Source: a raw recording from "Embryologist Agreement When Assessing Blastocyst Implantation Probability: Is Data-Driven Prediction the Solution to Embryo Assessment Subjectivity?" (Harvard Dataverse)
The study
143 time-lapse recordings, each of one human IVF embryo. The deposit's spreadsheets show that embryologists and a model graded the videos for implantation probability, and that three embryologists gave morphology scores. This embryo's grades and outcome are not given here. There are no treatment or control groups.

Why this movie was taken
It is one of the collection, not chosen for any event, and may be uneventful. One living embryo sits in a round microwell of a time-lapse incubator (EmbryoScope-type, inferred). Grey is label-free transmitted light at one focal plane, so anything out of that plane is blurred or missed; the large ring is the well wall. There are 473 frames about 15 min apart, from 0.5 to 118.5 h on the instrument's clock (zero inferred to be insemination): frame 100 = 25.1 h, 200 = 50.2 h, 300 = 75.2 h, 400 = 100.2 h. Some frames repeat; black frames 148-149 are an acquisition gap. Pixel size, insemination method and culture conditions are unknown; no stimulus is recorded. Labels are blanked, the image shrunk and compressed, with no registration; abrupt whole-field changes of position, focus or brightness are probably instrumental or from dish handling.

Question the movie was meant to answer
How does this embryo's appearance change over the recording, when, and what could an observer use to grade it?

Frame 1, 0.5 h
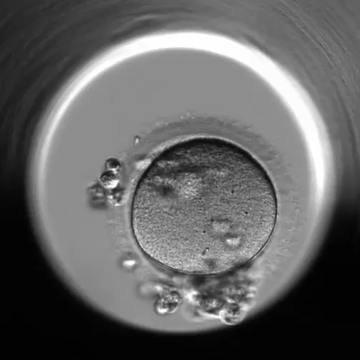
This is a single human egg at the very start of development, still one cell about half an hour after presumed insemination. Its large cytoplasm holds the maternal mRNA, proteins and mitochondria that run the first days. Around it lies the zona pellucida, a glycoprotein coat that binds sperm and later holds the blastomeres together. Here the zona is a pale band with a ragged outer edge, and rounded cells clumped on it are probably leftover cumulus or corona cells from the follicle.

In human embryos generally, sperm entry triggers calcium oscillations, completion of meiosis II and second polar body extrusion. Pronuclei then form, and cleavage divisions without growth follow. The embryonic genome takes over mainly around the 4–8-cell stage, before compaction and blastocyst formation. The recording tests how the timing, symmetry, fragmentation and blastocyst quality of this embryo could inform grading.

At present the cell is round and unbroken, with finely granular cytoplasm, and it nearly fills the zona, leaving little perivitelline space. No pronuclei are evident, as expected this early, so fertilization cannot be confirmed. A pale flattened body at the cell's edge, near one cumulus clump, could be the first polar body, but cells lying over the egg blur this reading.

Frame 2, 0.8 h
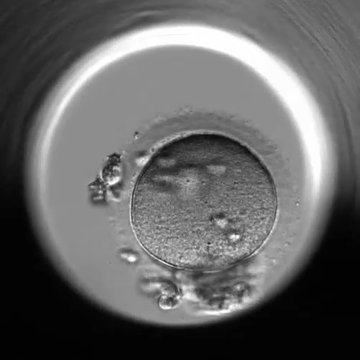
The egg remains a single cell, with no pronucleus, cleavage furrow or clear second polar body. That is expected 15 minutes on: in human eggs generally, finishing meiosis II takes a few hours after sperm entry and pronuclei appear later still. Any calcium signalling or cortical granule release would be invisible without a label, so this interval neither supports nor rules out fertilization. The cytoplasm keeps its fine granularity and the cell still fills most of the zona.

The attached cells, probably cumulus or corona, look different: the clump beside the egg has lost its smooth round outlines, and the larger mass below has flattened. They may be loosening or settling, but the field also shifted and the egg's edge changed contrast, so a new focal plane could explain much of this. A few dark specks over the egg have also changed position; debris or sperm are possible, but they cannot be identified.

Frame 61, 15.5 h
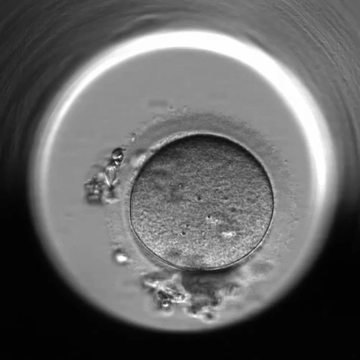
The egg stays a single cell through 15.5 h and shows no convincing sign of fertilization. Its outline remains round, its cytoplasm finely granular, and neither a second polar body nor paired pronuclei can be made out. In human zygotes generally, the second polar body leaves within a few hours and pronuclei are usually visible by about 16 h. Their absence now begins to matter: the egg may be unfertilized, arrested or slow, or its pronuclei may lie outside this plane. A ringed pale spot near 13 h is probably not a pronucleus; it sits where overlying patches appeared from the start, and it has faded again.

The attached cells, probably cumulus or corona, are the active part. Those beside the egg have stretched into a thin chain, and the mass below has lost rounded cells and become ragged. This progressive change makes real loosening, spreading or degeneration likelier than focus alone. The small dark specks over the egg remain unidentified.

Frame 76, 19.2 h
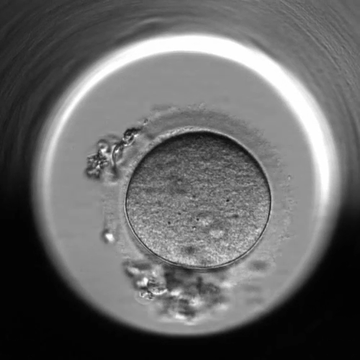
The egg passes through the usual 16–18 h fertilization-check window as a single cell, without clear evidence of two pronuclei or a second polar body. Two small pale patches persist side by side in its lower half, but they are much smaller than typical human pronuclei and show neither a crisp envelope nor nucleolar precursor bodies. They have also stayed in place since the first frames, so overlying attached cells or surface material explain them better. Fertilization stays unresolved: failure or delay would look like this, but so would a zygote whose pronuclei lie outside this one plane or are masked by the cells over it.

The egg, zona and attached cells also turn slightly together, by roughly 9 degrees between 18.0 and 18.5 h: both cell clumps, the isolated bright body and the pale patches shift around the same way. Pulling by the attached cells or a small disturbance could do this, so it is not evidence of egg activation. The lower clump, probably cumulus or corona cells, keeps reshaping and at times shows thin-walled rounded swellings, consistent with blebbing or degeneration.

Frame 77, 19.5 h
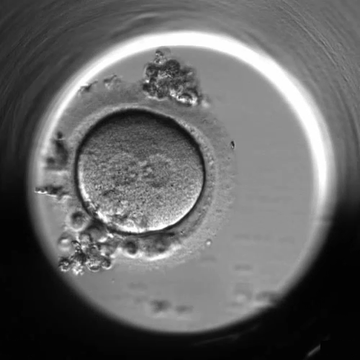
The cell now looks like a fertilized zygote: two rounded areas lie side by side near its centre, each about a quarter of its width, with small pale bodies gathered where they meet. These are probably the maternal and paternal pronuclei with nucleolar precursor bodies lining up at their interface, as usually happens in human zygotes when microtubules bring the pronuclei together. The faint rims keep this short of certain, and no second polar body can be identified, but fertilization is now the likelier reading: the pronuclei were probably hidden before by orientation or focus.

They need not have formed in these 15 minutes. The cell and its coat have shifted toward the well wall, and the attached cells, probably cumulus or corona, are now in new clumps around it. So sudden a rearrangement suggests handling, perhaps for a fertilization check, rather than cell migration. The cell also measures about an eighth narrower, which a new orientation or focal plane could explain, so shrinkage cannot be inferred.

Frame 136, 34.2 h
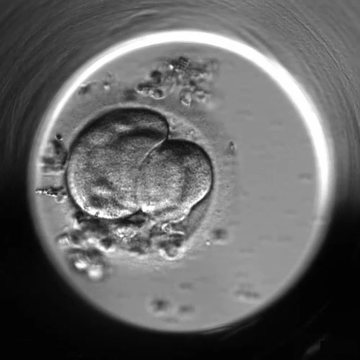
The zygote enters mitosis, divides once and then starts its second round of cleavage. The two rounded areas leave only a faint trace at 20.0 h and are gone by 20.2 h, leaving even, granular cytoplasm. The cell elongates at 23.0 h and is two overlapping blastomeres of roughly similar size by 23.2 h. The areas were therefore very likely pronuclei whose envelopes broke down to let the two parental genomes share a spindle, and an actomyosin ring probably then split the egg without growth. The upper blastomere's edge is ruffled until about 24 h and then smooths, consistent with cortical activity after cytokinesis. Both events are early: pronuclear fading falls below, and two cells near the 5th percentile of, a published range for ICSI-derived euploid embryos [PMC11540439], if the clock starts at insemination.

The embryo then holds at two cells for about 10 h, presumably replicating DNA and preparing for mitosis. At 33.8 h the right-hand cell looks smaller and a new curved edge crosses it, and by 34.2 h curved edges also cross the larger left-hand region. That suggests at least three overlapping cells, about 11 h after the first cleavage, but I cannot count them reliably. Irregular membrane at the right-hand cell's lower end may be fragmentation or transient blebbing, both relevant to grading if they persist.

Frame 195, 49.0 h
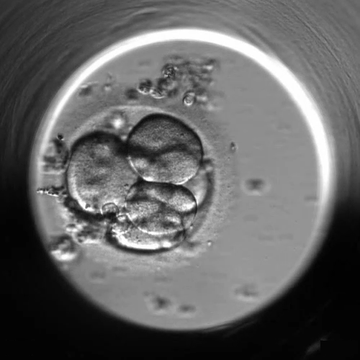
The embryo completes its second cleavage, rests at about four cells, then begins an asynchronous third round. The left-hand region notches and splits at 34.5 h, and three blastomeres are clearly in view by 34.8 h. Paired arcs crossing the upper and lower right-hand cells look like the outline of a fourth lying behind them, in a roughly tetrahedral packing. The two sister cells therefore divided within about an hour of each other. The arrangement then barely changes through 45 h, presumably while the cells replicate DNA and prepare for mitosis.

By 46.2 h the cells have reshaped and new boundaries cross the right-hand side. By 49.0 h the lower group contains smaller, overlapping cells while the left-hand and upper cells remain large, so I estimate at least five cells, possibly more. Unequal sizes are expected when sister lineages divide at different times, so they need not mean poor symmetry. Small round bodies appear between the blastomeres as they separate, by about 35 h, and some persist between the left and lower cells; they are probably minor fragments. Any embryonic genome activation at this stage would be invisible here.

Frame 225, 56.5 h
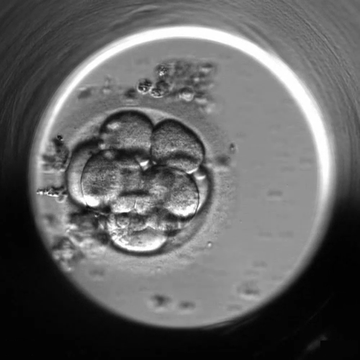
The embryo completes most of its third cleavage round in a quick burst, then rests at about eight cells. The large left-hand blastomere divides first: at 49.2 h a smaller round cell lies in front of a second curved edge, probably its sister. The large upper cell elongates at 50.8 h and has split by 51.0 h, leaving two similar daughters with a clear membrane between them. The size difference at 49.0 h therefore did largely reflect division timing, as suspected. Overlap keeps the count approximate.

From about 52 h the arrangement barely changes, consistent with interphase, when the cells would be replicating DNA and relying increasingly on embryonic transcription. Their rounded outlines and the open gap at the centre show that they have not compacted. About eight cells by 51.0 h is fast, slightly ahead of the 3rd percentile (51.9 h) for ICSI-derived euploid embryos [PMC11540439], if clock and count are right. The third round took about five hours. Small rounded bodies remain among the lower cells, probably limited fragmentation, though overlapping membranes could exaggerate it.

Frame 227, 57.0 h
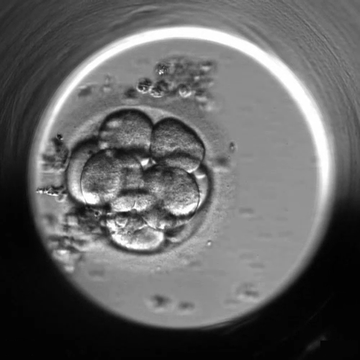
The embryo stays at about eight cells, with no new furrow and no sustained change in blastomere shape over this half hour. That fits the interphase suggested earlier: the cells are probably replicating DNA and building up embryonic transcripts and proteins, none of which shows without a label. They still bulge separately around the central gap, so the E-cadherin-based adhesion and cortical tension that generally drive compaction have not yet visibly flattened them together.

At 56.8 h, the curved edges of the two front blastomeres can be followed farther across the lower centre, then become harder to trace again by 57.0 h. A brief focal change explains this better than cells moving out and back. It suggests that the paired pale patches between these blastomeres are overlapping parts of whole cells rather than fragments. A few small round bodies do persist in the lowest group, so limited fragmentation remains the likely reading.

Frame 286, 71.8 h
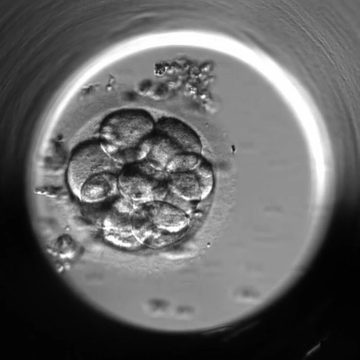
The embryo rests at about eight cells for most of this interval, then enters its fourth cleavage round. Until about 67 h the blastomeres mostly keep their shape and neighbours, so interphase lasted about 16 h after the third round, presumably allowing DNA replication and growing embryonic transcription.

The lower cells go first: between 67.2 and 68 h a new boundary sets off a smaller cell at the lower right, and a rounded cell moves into the former central gap. Two overlapping cells then lie at the bottom, and the front left cell loses its old outline. The arrangement holds for about two hours. A second burst follows between about 70.5 and 71.2 h, when the central and right-hand cells give way to many smaller ones while the upper and far left cells remain large. I estimate 10–14 cells by 71.8 h, dividing asynchronously. A focal shift also contributes, since previously blurred attached cells are now sharp, but it cannot easily explain so many new boundaries.

The small ovals at left and right look smaller than equal daughters should, so unequal division or fragmentation is possible. Distinct cell outlines show that compaction has not clearly begun.

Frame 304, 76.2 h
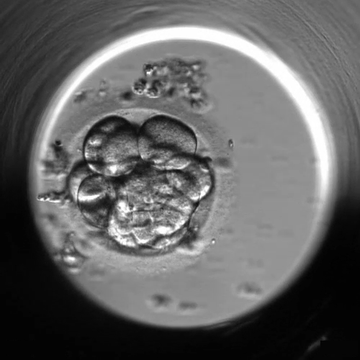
The embryo begins compacting, but only part of it takes part so far. From about 74.0 h the lower and central blastomeres press together. The gaps and rounded outlines between them fade, and by 76.2 h they form one lumpy mass with a smoother shared border. The two large upper cells and the left-hand cells stay round and sharply outlined, so focus alone is an unlikely cause.

In other human embryos, rising actomyosin contractility at the outer cell surfaces, with E-cadherin adhesion, pulls blastomeres together; that is probably happening here. The outlying cells may be late, preparing to divide, or less contractile. Lasting exclusion would leave fewer cells for the blastocyst and could lower its grade, but it is too early to call.

The small left-hand oval at 71.8 h now looks like the visible edge of a whole blastomere, weakening my suggestion of fragmentation there. Merging outlines make a new cell count unreliable.

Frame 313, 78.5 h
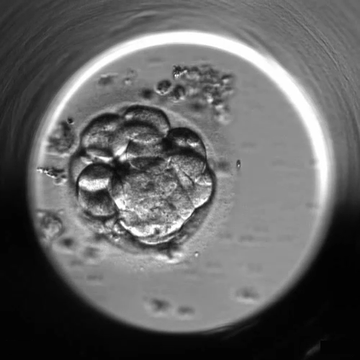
The two large upper blastomeres now divide, so they were probably late in the cycle rather than unable to compact. The upper left cell is whole at 76.5 h but by 77.0 h has given way to at least two smaller cells separated by new membranes. The upper right cell is still round then and follows by 77.5 h. One new cell's ruffled outer edge soon smooths, which fits brief blebbing during cytokinesis rather than lasting fragmentation. These are probably the last of the fourth-round divisions, which would then span roughly ten hours.

The lower mass goes on compacting: its internal boundaries fade and by 78.5 h its border is smoother, though the embryo and its surroundings also turned slightly and focus may contribute. The new upper cells still bulge but lie closer to the mass, so they may yet join it. The left-hand cells remain distinct, and small round bodies beneath them may be fragments, leaving possible exclusion as the main grading concern.

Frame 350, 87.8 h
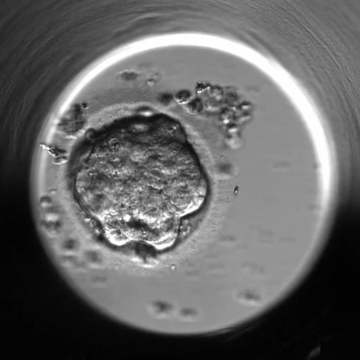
The embryo finishes compacting into a morula, about 11 h after it began. The upper cells join one another first, sharing a smooth outer border by 80.0 h, while the left-hand cells are still separate. Those cells flatten against the mass by 83.0 h, and by 84.8 h nearly every blastomere lies within one continuous outline. Rising cortical tension and E-cadherin adhesion probably drew the latecomers in, so the exclusion I worried about did not happen for these large cells. A few small round bodies stay outside, mainly along the lower border, and are probably excluded fragments.

The mass then changes shape: one lobe bulges from the lower edge by 86.2 h, and at least two by 87.8 h, while its interior becomes more finely mottled. Cells rounding up for a fifth division could explain this, or local loosening of compaction. No fluid-filled cavity is visible yet. For grading, the near-complete compaction is favourable.

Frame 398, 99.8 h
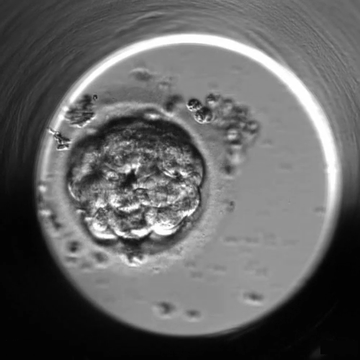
The morula stays compacted but restless, and its outer cells repeatedly bulge and are drawn back in. The lower lobes seen at 87.8 h have largely flattened by 89.8 h, so they were not lasting decompaction. Meanwhile a rounded lobe swells on the right from about 89 h and is almost flush again by 90.5 h. Further bulges appear on the left from 90.5 h, at the top from 91.8 h and beside it from about 93.5 h. By 94.5 h a box-shaped swelling stands out on the left and persists, less clearly, beyond 97.8 h. Most last one to three hours. Outer cells rounding up for asynchronous fifth-round divisions could explain this, as could uneven cortical contractility or large blebs; no furrow is clear enough to decide.

From about 98 h internal cell borders reappear and the lower edge becomes notched, and by 99.8 h the mass looks cobbled, with many smaller rounded cell outlines and a dark central cleft. The attached cells have also changed focus, so this may partly be a view of the embryo's surface, but more cells or partial loosening are plausible too. The cleft could be an intercellular gap or early fluid, yet there is no clear blastocoel, swelling or zona thinning. Human embryos often begin cavitating around this time, so the delay is not yet meaningful for grading.

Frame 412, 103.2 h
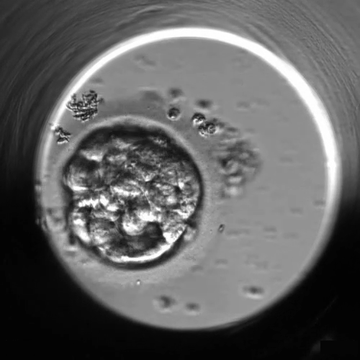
The embryo may be starting to cavitate, the first step from morula to blastocyst. A lobe swells from its lower right edge by 101.5 h and looks like one smooth, rounded outer cell at 102.0 h. It then flattens: by 102.8 h a dark, lens-shaped area lies behind its thin outer rim, and by 103.2 h a broader dark area sits inside a smooth, stretched lower border. In other mammalian embryos, outer trophectoderm cells seal with tight junctions and pump sodium inward, so water follows and collects between cells; fluid gathering behind this cell would explain the one-sided change. A single outer cell simply spreading over its neighbours, or a large bleb, remains possible, and the embryo's shift and refocusing by 103.2 h exaggerate the last step.

The central cleft fades by 100.2 h, so it was probably a transient gap rather than the cavity's origin. A rounded cell on the left stays distinct throughout, perhaps poorly integrated or late dividing. If confirmed, cavitation near 102–103 h is within the usual human range [PMC11540439]; inner cell mass and trophectoderm cannot yet be graded.

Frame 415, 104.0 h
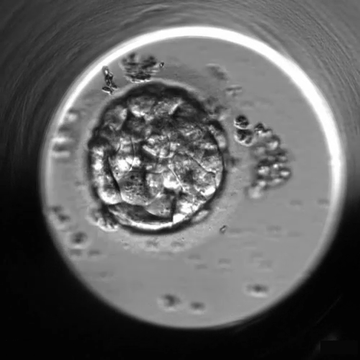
The embryo's possible early cavity becomes less convincing, because the dark band along the lower border now looks at least partly like a stretched outer cell. Through 103.8 h it stays a dark area inside a smooth rim, and the rounded cells jutting into it give way to a flatter upper edge. By 104.0 h it is a thin crescent that tapers at its ends and carries granules over much of its length, as flattened cytoplasm would. A small, clearer triangular pocket between the crescent and the cells above is a better candidate for fluid. The embryo is hardly wider, so no fluid has yet enlarged it.

Straight cell borders meeting at angles appear on the right by 103.8 h and more widely by 104.0 h. They suggest outer cells stretching into an epithelium, the future trophectoderm, though sharper focus on the surface contributes. Between the last two frames the embryo and attached clumps turn together by roughly 20 degrees and shift, probably a disturbance, so the crescent's new position is not itself growth. The left-hand notch beside the rounded cell is also less marked by 103.8 h, before the turn, weakening my concern about its integration.

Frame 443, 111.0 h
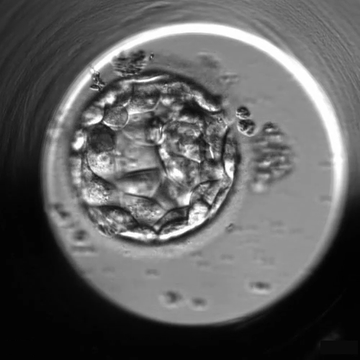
The embryo becomes a blastocyst: its cavity opens clearly and the whole embryo begins to expand. Until 106.2 h it stays crowded with rounded cells and hardly grows. Clear spaces then open among the cells left of centre, and between 108.8 and 111.0 h they enlarge into a broad cavity still crossed by thin strands, probably stretched cell borders. The embryo's diameter rises by roughly 15%, mostly after 107.5 h, as expected if a sealed trophectoderm pumps in ions and water follows. The lower crescent stays a thin, granular band, and by 109.8 h a rounded cell occupies its left end. It was therefore probably outer cells rather than the first cavity, and the main cavity opens elsewhere.

Outer cells flatten into a scalloped layer, probably trophectoderm, while a cluster gathered on the right by 109.8 h is probably the inner cell mass. Both now offer grading features, though overlap limits judgment. Two dark, rounded cells on the left could be dividing, poorly integrated or degenerating. A blastocyst by about 110 h is timely, close to the published median for euploid embryos [PMC11540439].

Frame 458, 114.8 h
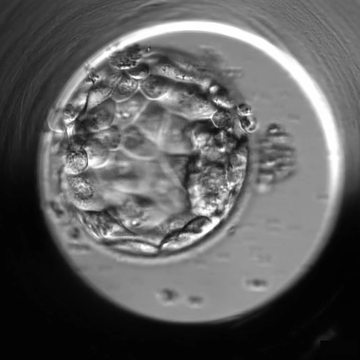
The blastocyst expands steadily, its cavity now filling most of the interior. Its diameter rises by roughly 15–17%, or rather more than half again in volume if it is near spherical, and the zona along the lower right thins as the embryo presses outward. This suggests that the trophectoderm is well sealed, with ion pumping and water entry outpacing leakage. The strands crossing the cavity fade by about 113 h, while broad, faint polygons spread across it, probably trophectoderm cells stretched over the near or far wall.

The right-hand cluster gathers into a compact, granular mass against the wall, strengthening its reading as inner cell mass. Cells also keep dividing: one broad upper cell at 113.0 h is two rounded neighbours by 113.2 h. The dark left-hand cells give way to several smaller outlines by 114.8 h, so division or refocusing now looks likelier than degeneration.

A small thin-walled swelling stands outside the left edge in the last frames, at 114.5 and 114.8 h. It could be a bleb or early herniation through the zona, but so short a view cannot establish hatching. Expansion and the two distinct lineages favour a better grade.

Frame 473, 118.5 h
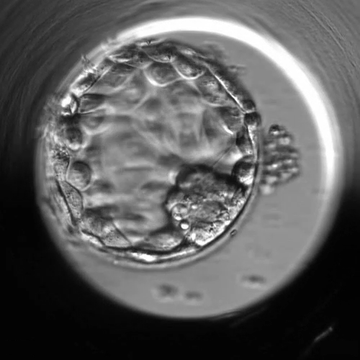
The blastocyst ends the recording expanded and still inside its zona, with its inner cell mass drawn into a compact knob. At 114.8 h this cluster was a long band on the right-hand wall. From 115.5 h its upper end recedes, leaving separate cells along the wall that are probably trophectoderm, and by 118.0 h the rest is rounded and projects into the cavity. Stronger cell-cell adhesion and cortical tension probably gather it, although slight rotation or refocusing may contribute. A fine strand reaches from it to the wall by 118.0 h, resembling the cytoplasmic strings often seen between inner cell mass and trophectoderm in other human blastocysts [PMC9366165].

Diameter rises by nearly 10%, so fluid pumping still outpaces leakage. The outer cells flatten into a more continuous, many-celled trophectoderm and are still proliferating: one on the left wall rounds up by 116.8 h and is two smaller neighbours by 117.2 h. Small round bodies appear beside the inner cell mass from 116.0 h and may be extruded or dying cells, but blebs are possible. The left-hand swelling shrinks from 116.0 h, so it was probably a bleb rather than hatching. An observer could grade this as an expanded blastocyst with two well-defined lineages; implantation cannot be inferred.

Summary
A human preimplantation embryo first divides its cytoplasm without growing, then builds a sealed epithelium that inflates it with fluid. The egg stayed one cell until two probable pronuclei came into view at 19.5 h. These were gone by 20.2 h, and the cell split in two at 23.2 h. A second round, at about 33.8–34.5 h, gave about four cells. A third, from about 46.2 to 51.0 h, gave about eight. After roughly 16 h, probably mostly interphase, a fourth asynchronous round ran from about 67 to 77.5 h.

Compaction began around 74–76 h and was nearly complete by 84.8 h, probably through E-cadherin adhesion and cortical tension. The morula's outer cells then bulged repeatedly until about 98 h. Small fluid pockets may have formed from about 103 h, but clear spaces opened only after 106.2 h and a broad cavity between 108.8 and 111.0 h. Ion pumping and water entry across the trophectoderm probably drove the expansion: diameter rose by about half between 104 and 118.5 h. By the end the blastocyst had a compact inner cell mass, many trophectoderm cells, some still dividing, and a thinned zona.

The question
The movie answers this partly. It shows the order and timing of change clearly: probable pronuclei at 19.5 h, two cells at 23.2 h, about four at 34.5 h, about eight at 51.0 h, a compact morula at 84.8 h and an expanded blastocyst at 118.5 h. An observer could grade cleavage timing, limited fragmentation, near-complete compaction, expansion, inner cell mass and trophectoderm; most look favourable. Against a published range for ICSI-derived euploid embryos [PMC11540439], the early cleavages were fast and the full blastocyst was near the median, if clock zero is insemination. Overlap in one focal plane makes exact cell counts, symmetry and fragmentation uncertain, and no second polar body was identified. Fertilization rests on the probable pronuclei and later development; their absence from view before 19.5 h shows how one plane can hide a key feature. Ploidy and implantation potential cannot be judged, and this embryo's actual grade is not given.

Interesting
1. Two large upper blastomeres stayed round while their neighbours compacted, divided by 77.5 h, then joined the mass by 84.8 h. Cell-cycle stage may delay compaction without excluding a cell. I am fairly confident of the sequence, less of the cause. Imaging live DNA and membrane dyes in donated research embryos could test whether division precedes joining.

2. The main cavity opened left of centre after 106.2 h, away from the dark crescent seen at the lower border near 103 h. The crescent was probably mostly a stretched outer cell, with at most a small fluid pocket above it. Several clear spaces then appeared before one dominated, as in models where a cavity forms by coarsening of many small lumens [PMC8445475]. My confidence is moderate, because the embryo turned and was refocused. Three-dimensional imaging with a fluid-phase dye would follow each space.

3. The inner cell mass rounded from a band into a knob after 115.5 h, with a fine strand to the wall and small round bodies beside it. This could reflect adhesion and tension, with cell loss. The rounding is fairly certain; the strand and bodies are tentative. Z-stacks, lineage markers and a caspase reporter would help.

